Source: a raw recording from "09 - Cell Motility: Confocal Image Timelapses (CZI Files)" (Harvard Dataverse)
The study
Live cells in hydrogels (3D culture inferred) were imaged hourly for cell tracking in three conditions, Control, Stiff and CondMed (inferred: untreated, gel stiffening, conditioned medium). Each had three gels and three fields per gel, in four sessions. Species, cell type and gel composition are not stated.

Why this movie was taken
It is one recording of many, not chosen for what it shows: Stiff, gel 1, field 1, first session. Left (grey): constitutive red reporter, maximum projection of 27 confocal planes (nominal step 5.67 µm), so depth is lost. Right: the same signal in red over brightfield (grey, middle plane only), which the authors used to track gel drift. 10x/0.30; both panels show the same 639 µm field, 1.07 µm/pixel. 11 frames, 1 h apart, labelled hours 2-12; what hour 0 marks and when stiffening occurred are unknown. Contrast is fixed within the movie; the brightest parts saturate. Drift in xy and focus is uncorrected: shared motion is gel or stage drift, and cells can brighten or fade by changing depth. Brightfield also shows objects outside the imaged depth, so lack of red does not mean lack of reporter. The identity of any large round outlines is not recorded.

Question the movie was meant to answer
Do labelled cells in a stiffened gel move or change shape over these 10 h, beyond motion shared by the whole field?

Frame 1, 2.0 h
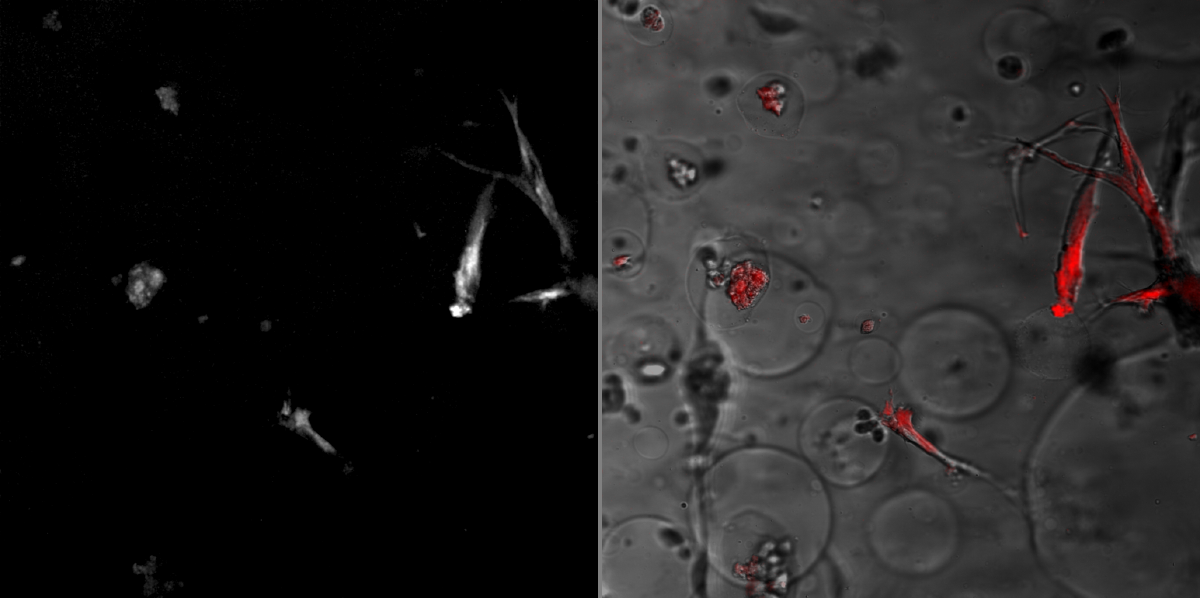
The labelled cells here are probably embedded in a hydrogel that has been, or will be, stiffened. The elongated ones already have the spindle, branched shapes typical of mesenchymal-like cells. In other 3D gels, such cells move by extending actin-driven protrusions, gripping the matrix through integrins and pulling with actomyosin, often while cutting or remodelling the polymer around them. Stiffening can strengthen grip and tension, but a tighter network can also trap the cell body, so the movie asks which cells still move or reshape.

At 2 h, several cells near one edge are well spread. One is a long spindle with its brightest reporter in a knobby end, and its neighbours send thin, forked processes from what looks like a shared dense base. Farther in, a smaller cell has a ragged, branched end and draws out a thin tail that brightfield follows well beyond its reporter. These cells have therefore already made room for long extensions.

Other labelled bodies are compact and granular, some lying within round outlines of unknown identity. They lack processes and are probably rounded, fragmenting or dead cells, though their shape alone cannot settle this. A single frame gives polarity of shape, not direction of travel.

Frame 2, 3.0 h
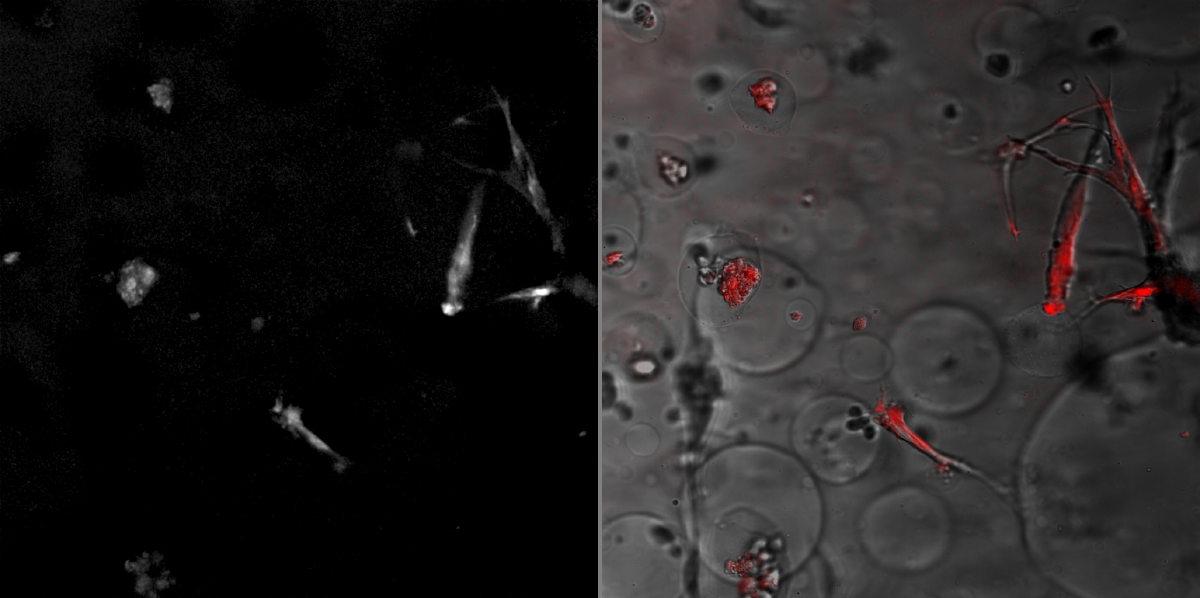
The cells mostly hold their positions in the gel over this hour. Spread cells, compact bodies and round outlines all shift together by roughly 9 µm, so that displacement is gel or stage drift rather than migration. The long spindle keeps its length and bright knob, consistent with a cell still anchored or confined by the matrix, though one hour is too short to tell these apart.

The short cell beside the dense base shows a more distinct side spur, perhaps a small actin-driven protrusion. The smaller branched cell keeps its ragged end, while its reporter becomes clearer toward the tail, along a path brightfield already showed.

Among the forked cells, one thin process fades while another, already present in brightfield, gains signal. With faint bodies also appearing elsewhere and background rising, a change in sampled depth is likelier than retraction and regrowth. The compact granular bodies still extend no processes.

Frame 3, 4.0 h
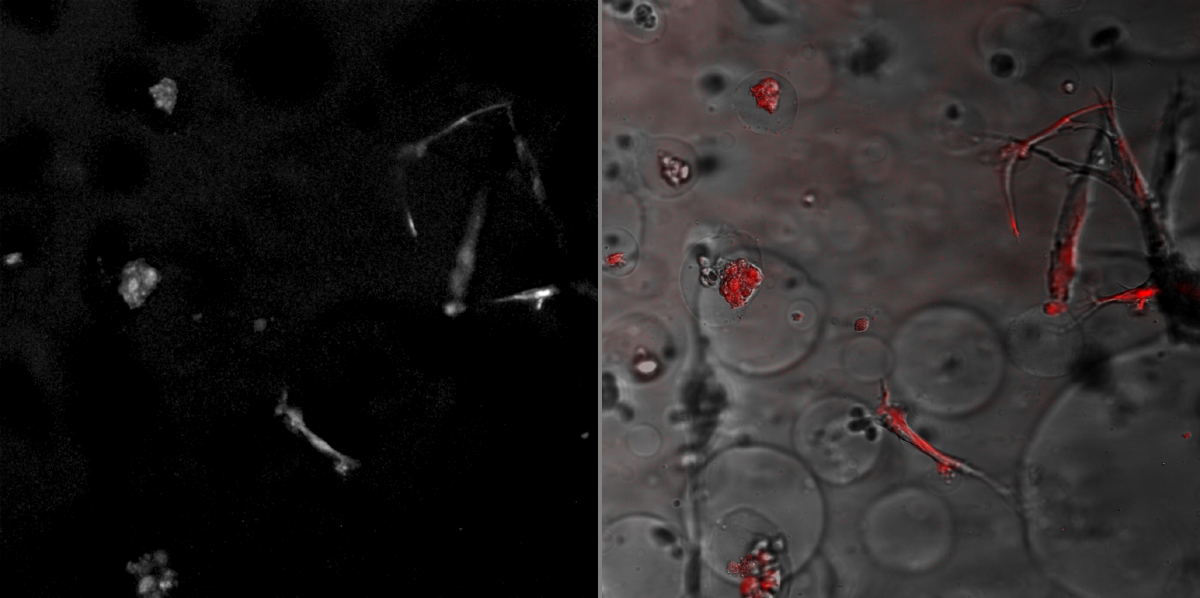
The spread cells stay in place for another hour, and none clearly grows or withdraws a protrusion. The field shifts only about 2-3 µm, yet brightfield contrast changes more than in the hour before, so the sampled depth has probably moved farther through the cells. The small branched cell fits this. Reporter now fills an upright process at its ragged end, but brightfield already showed that process at 2 and 3 h, and the broad end remains beside it. Reporter also advances about 7 µm toward the tail and appears in a cluster of granules beside the body. A tilted cell would look like this while standing still.

Among the forked cells, the reporter strengthens along the arching process and its downward branch but fades in the neighbouring arm and long spindle. Their brightfield outlines persist, which supports a changing sampled depth rather than regrowth and retraction. The short cell's spur persists at similar length, whether it is a stub of the cell or material stuck to it. The compact bodies still send out no processes.

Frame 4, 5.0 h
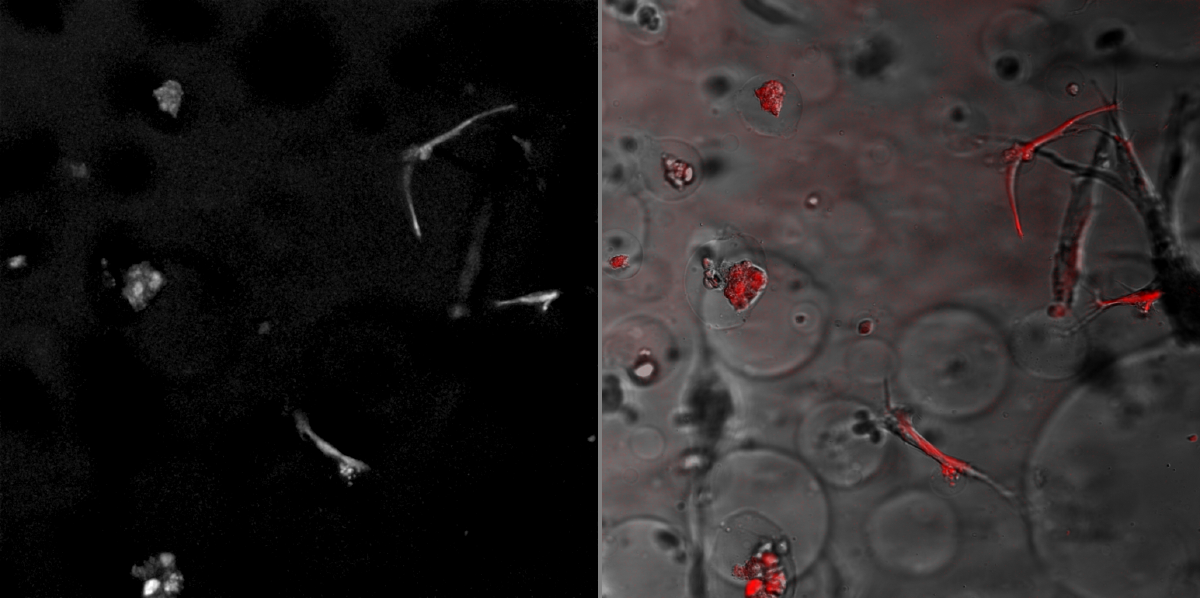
The spread cells still hold their places, and the one likely shape change is in a bright, refractile body inside a round outline, near the edge opposite the dense base. Its long axis, level until 4 h, begins to tilt, and its centre shifts about 6 µm relative to its own outline while a small bright spot beside it stays put. A rounded cell contracting unevenly or rolling within a pocket could do this, but it has almost no reporter and is out of focus, so depth may contribute.

Elsewhere the field shifts together by about 5 µm. The forked cell's arch and downward branch now carry strong, continuous reporter, but the branch tip moves only with the field, so the cell has not lengthened. The long spindle and neighbouring arm lose most of their reporter while their brightfield outlines remain. At the same time, a compact body in another round outline and fragments beside a third gain signal. Opposite changes in separate cells fit a shift in sampled depth better than coordinated changes in reporter expression.

Reporter leaves the small branched cell's upper process, still visible in brightfield, and advances toward its tail, as expected of a tilted cell. The short cell keeps its spur at similar length. The spread cells are probably anchored or confined, but the frames cannot attribute that to stiffening.

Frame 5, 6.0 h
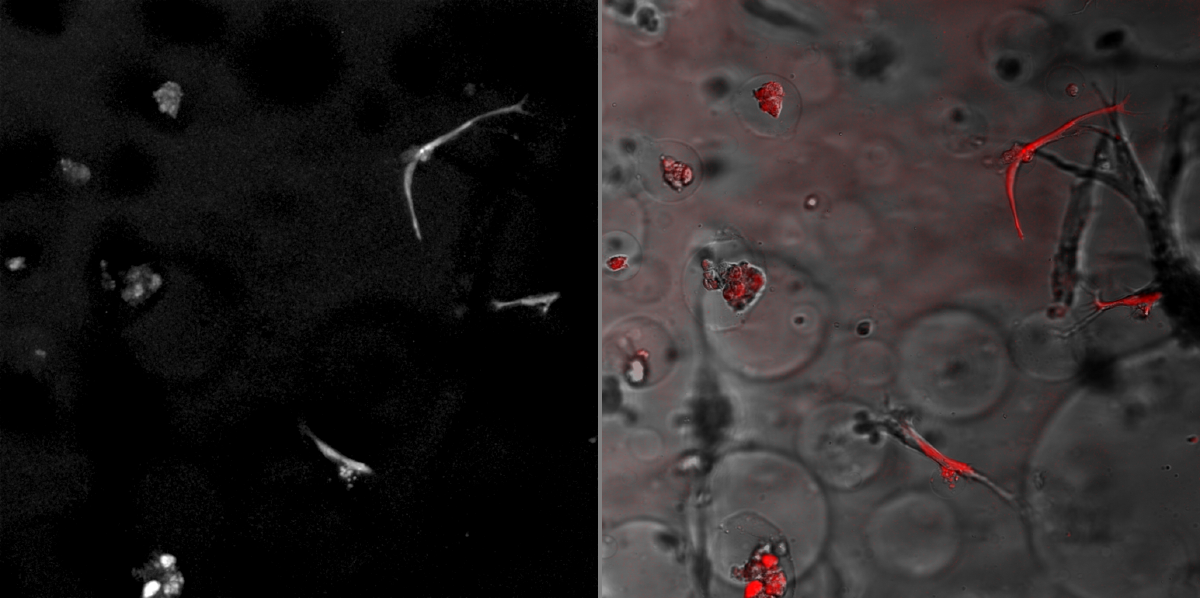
The body inside the round outline near the edge has now turned upright. Its bright core, which lay level until 4 h, stands on end, about 5 µm farther across the outline, and a faint stalk leans out from its upper end. Reporter appears for the first time here, in a small knob beside the body that brightfield has shown since 2 h. Other compact bodies keep their silhouettes as focus changes, so this is probably a living cell elongating and starting a protrusion, although the stalk is still blurred.

The spread cells remain in place while the field shifts about 1-2 µm. The far tip of the forked cell's arch now ends in a small fork, about 10 µm farther out, but that fork lies on fine processes brightfield already showed radiating from the junction. It has therefore come into the sampled depth rather than grown. The downward branch keeps its length.

Depth is clearly still changing: the long spindle and neighbouring arm are almost without reporter although their outlines persist, the largest compact body loses about half its signal, and another compact body gains it. The small branched cell's upright process blurs in brightfield, which fits defocus better than retraction. The short cell keeps its spur, and the granular compact bodies still form no processes.

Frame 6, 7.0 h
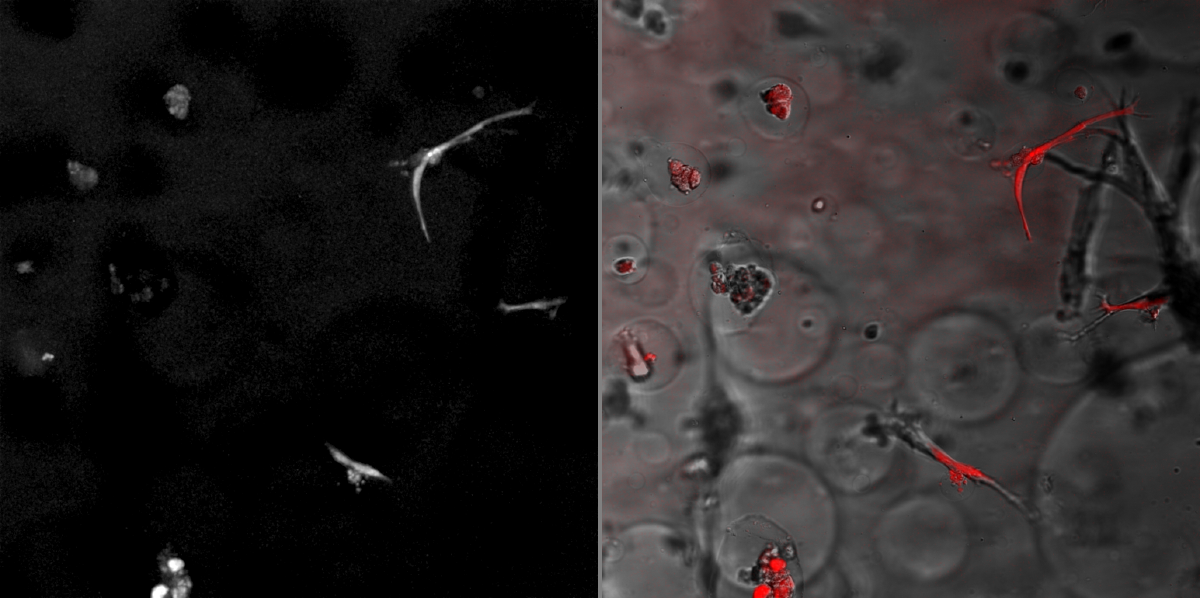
The cell inside the round outline near the edge now clearly extends a protrusion. Brightfield resolves a thick stalk leaning from the body and ending in several fine, beaded tips, perhaps 10 µm beyond where the blurred stalk ended an hour ago. Reporter glows faintly through the body and strongly in the knob beside it. Actin assembly could push the stalk out this fast, though sharper focus also makes the tips easier to see. The body sits a few micrometres farther from the knob, so the cell is shifting within its outline as it reaches.

The spread cells hold their places; nearly all their motion is a shared field shift of about 9 µm. On the forked cell, faint spots of reporter appear opposite the arch, 15-20 µm from the junction. They lie on a lump that brightfield already showed as a blur, so this is probably granular material entering the sampled depth, not a new process. The arch and downward branch move with the field.

In the small branched cell, reporter recedes from the upper end and reaches farther into the tail while the granular side cluster stays put, again as expected of a tilted cell. The large compact body loses almost all its reporter but keeps its outline, which favours depth change. The short cell retains its spur.

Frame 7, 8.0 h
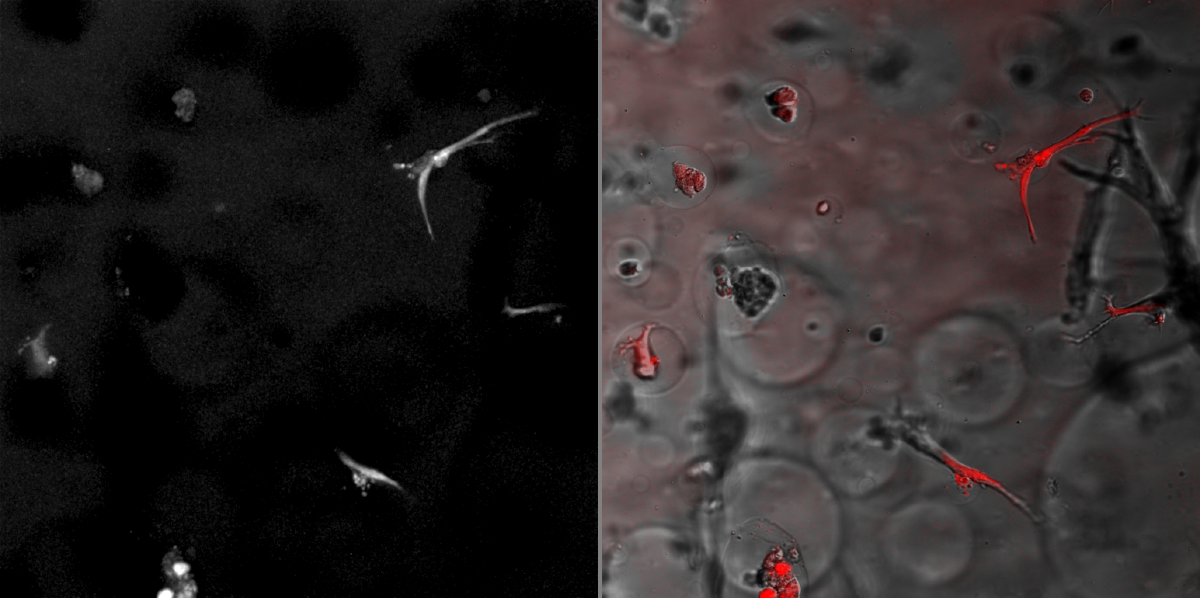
The cell inside the round outline redirects its protrusions. The stalk that leaned to one side at 7 h has given way to an upright process whose tip, close to the outline, lies roughly 20-25 µm from the earlier tips, while a knobby, beaded side arm remains on the side where they were. The cell may have pushed out a new process by actin assembly as the old stalk thinned into the side arm, or the stalk may have swung upright; hourly frames cannot separate these. Reporter now fills the thick body and both arms, partly because the cell has come into the sampled depth, but the change of direction is already clear from brightfield. A cell that reshapes like this is probably alive.

The other spread cells stay put apart from a shared field shift of about 6-7 µm. In the small branched cell, reporter reaches roughly 10-20 µm farther along the tail already seen in brightfield, while its side cluster moves only with the field, again fitting a tilted cell. The forked cell's branches keep nearly the same reach, and the spots beside its junction brighten in place. The short cell's spur loses its reporter link to the body, and two compact bodies dim while their outlines remain. Depth change explains these losses better than retraction or death.

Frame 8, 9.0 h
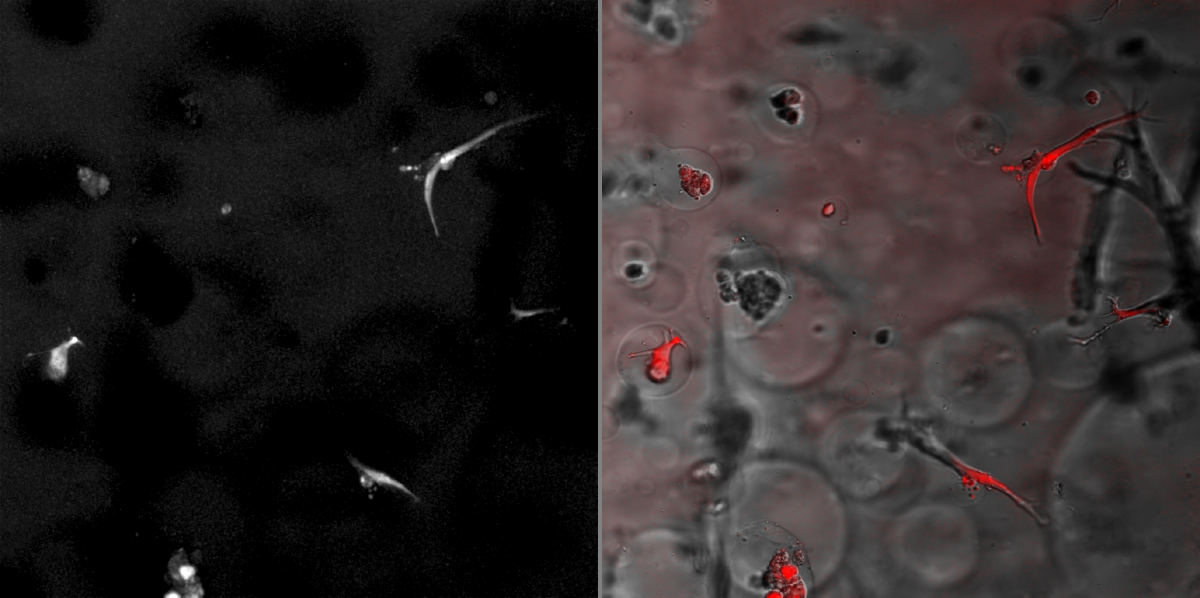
The cell inside the round outline reshapes strongly again and shifts its body. After the shared field shift of about 7 µm is removed, its base has moved roughly 6 µm away from the side arm, while the arm's tip stays within about 3 µm. The upper part of the cell leans the same way, ending in a bright knob with short projections roughly 20-25 µm from the earlier upright tip. The side arm is drawn into a thin, straight thread ending in a bead, as if the cell has pulled away from an anchored tip. Actomyosin tension with new protrusion at the knob could do this. The cell also brightens as more of it enters the sampled depth, but depth alone should not move the base while leaving the arm tip behind.

Other spread cells hold their places. The forked cell's arch and downward branch keep their course, and the row of spots beside its junction stays where it was. The short cell's spur fades, while one compact body almost loses its reporter and a small round one gains it. These mixed changes again fit depth sampling.

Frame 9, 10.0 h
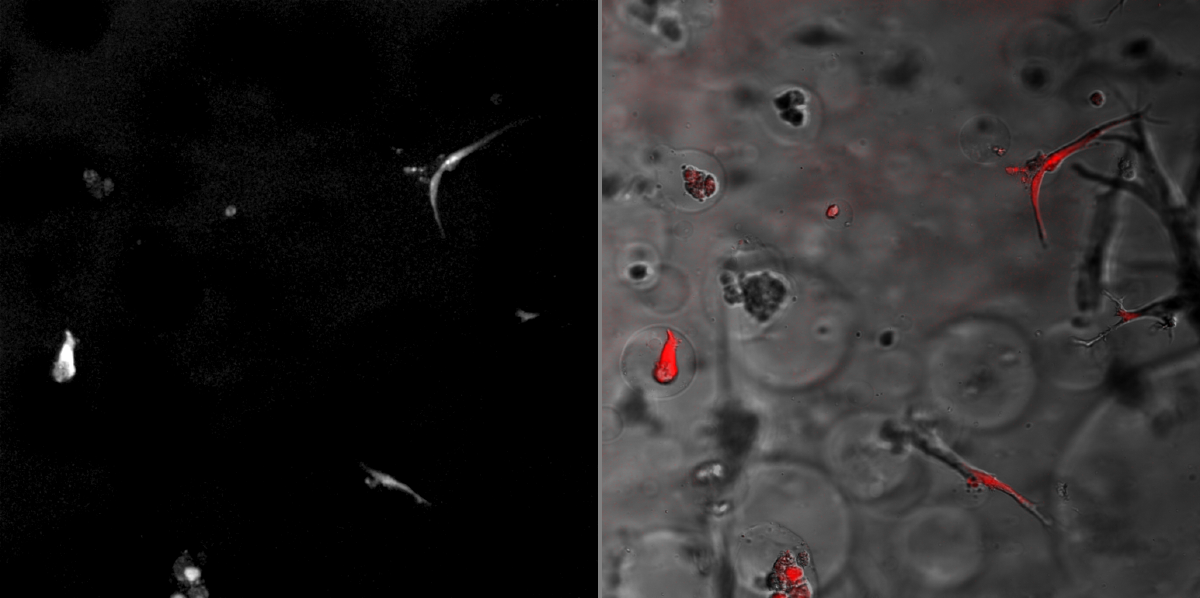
The branched cell inside the round outline has become a simple teardrop, the clearest shape change of this hour. After the shared shift of about 5 µm is removed, its base holds its place, while the beaded side thread is gone and the upper end is upright again, roughly 17 µm from where the leaning knob should be. A small nub remains at the knob's expected position, so the lean at 9 h was not the start of sustained travel. The cell has probably withdrawn its thin arm and drawn cytoplasm into a thicker body through actomyosin contraction. Changed depth could also hide the arm, though the body's stronger reporter shows that the cell itself remains sampled.

Other spread cells do not migrate. The short cell's reporter shrinks to a central patch while brightfield shows its arms at both ends, and the small branched cell keeps its tail outline, so neither loss proves retraction. The arch and downward branch keep their reach in brightfield. One compact body's reporter dims into separate lobes, but brightfield already showed it lobed and its outline is unchanged, so this is a different slice rather than new fragmentation.

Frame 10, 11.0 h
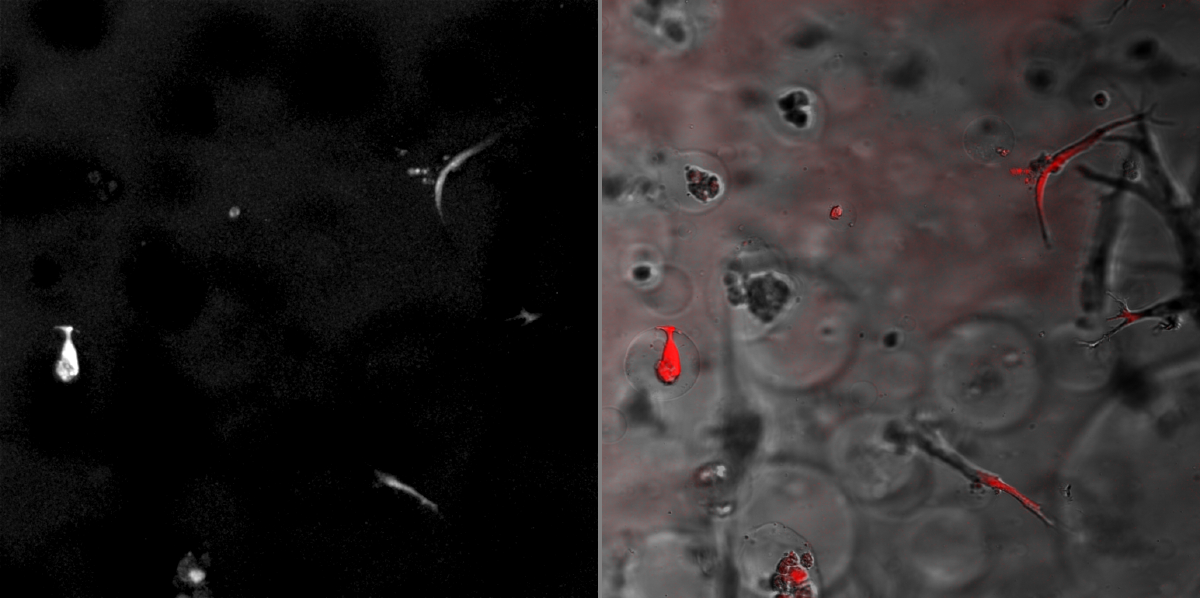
The teardrop cell inside the round outline sends out fine processes again, but from the tip of its neck. With the shared shift of about 4-5 µm removed, its base stays put and its upper end reaches only about 6 µm farther. That end now splits into a T: one thin arm of roughly 15 µm and a shorter one opposite, above a slimmer neck. Actin assembly could build such arms within an hour. Because they spread along the round outline, the tip may be feeling along an interface there, though what that outline is remains unknown. The cell has been extending and withdrawing protrusions since at least 7 h. Its base shifted while it leaned but has held still for the last two hours, so it is reshaping without leaving its outline.

Elsewhere, cells hold their places. A thin arm of the short cell faintly regains reporter, the forked cell's outer arch loses it, and it reaches farther along the small branched cell's tail, while the brightfield outlines barely change, again fitting depth sampling. The compact body fades to three faint lobes.

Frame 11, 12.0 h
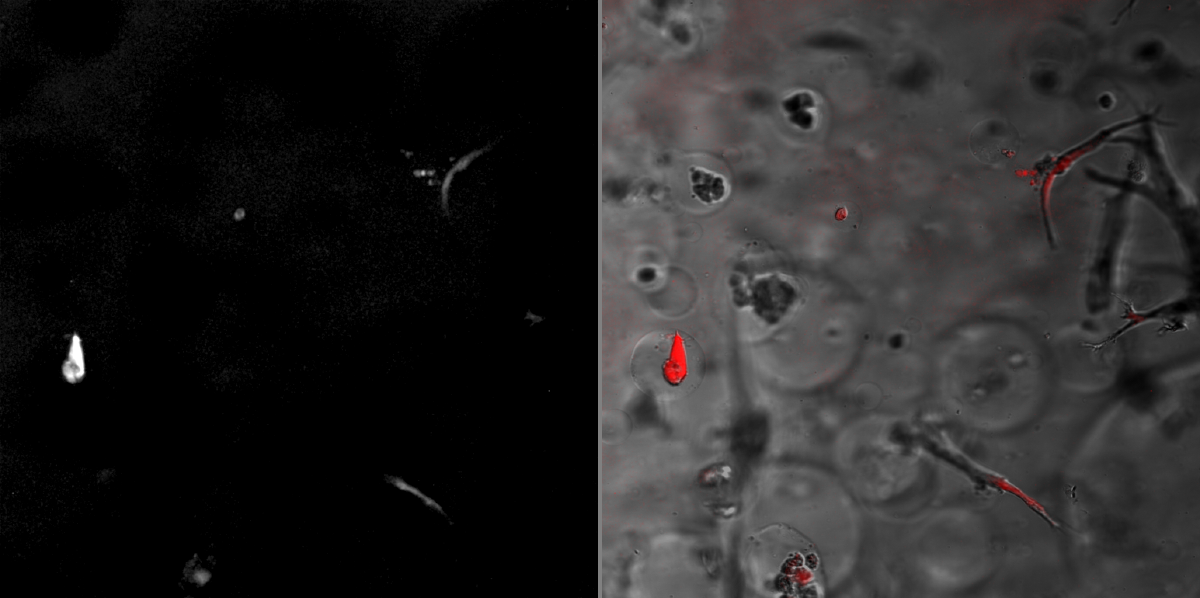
The teardrop cell inside the round outline draws back its fine tip arms while its neck fills out. With the shared field shift of about 6 µm removed, its base stays in place and its tip sits about 7 µm lower. The T is reduced to a faint trace of its longer arm and a pointed end, and the narrowest part of the neck widens from roughly 7 to 12 µm. Actin disassembly and contraction could return cytoplasm from the arms to the neck, but signal falls across much of the field, so depth change may also hide thin arms. The broader neck and lower tip are better evidence of reshaping than the faded arms.

Other cells show no convincing travel. The short cell's reporter shrinks again and the three-lobed compact body loses it, while both brightfield outlines persist.

Over these 10 h, the movie supports repeated reshaping in one cell, whose body shifted back and forth by several micrometres within its outline before its base settled, without clear migration in any. Stiffening may limit travel, but this recording alone cannot show that.

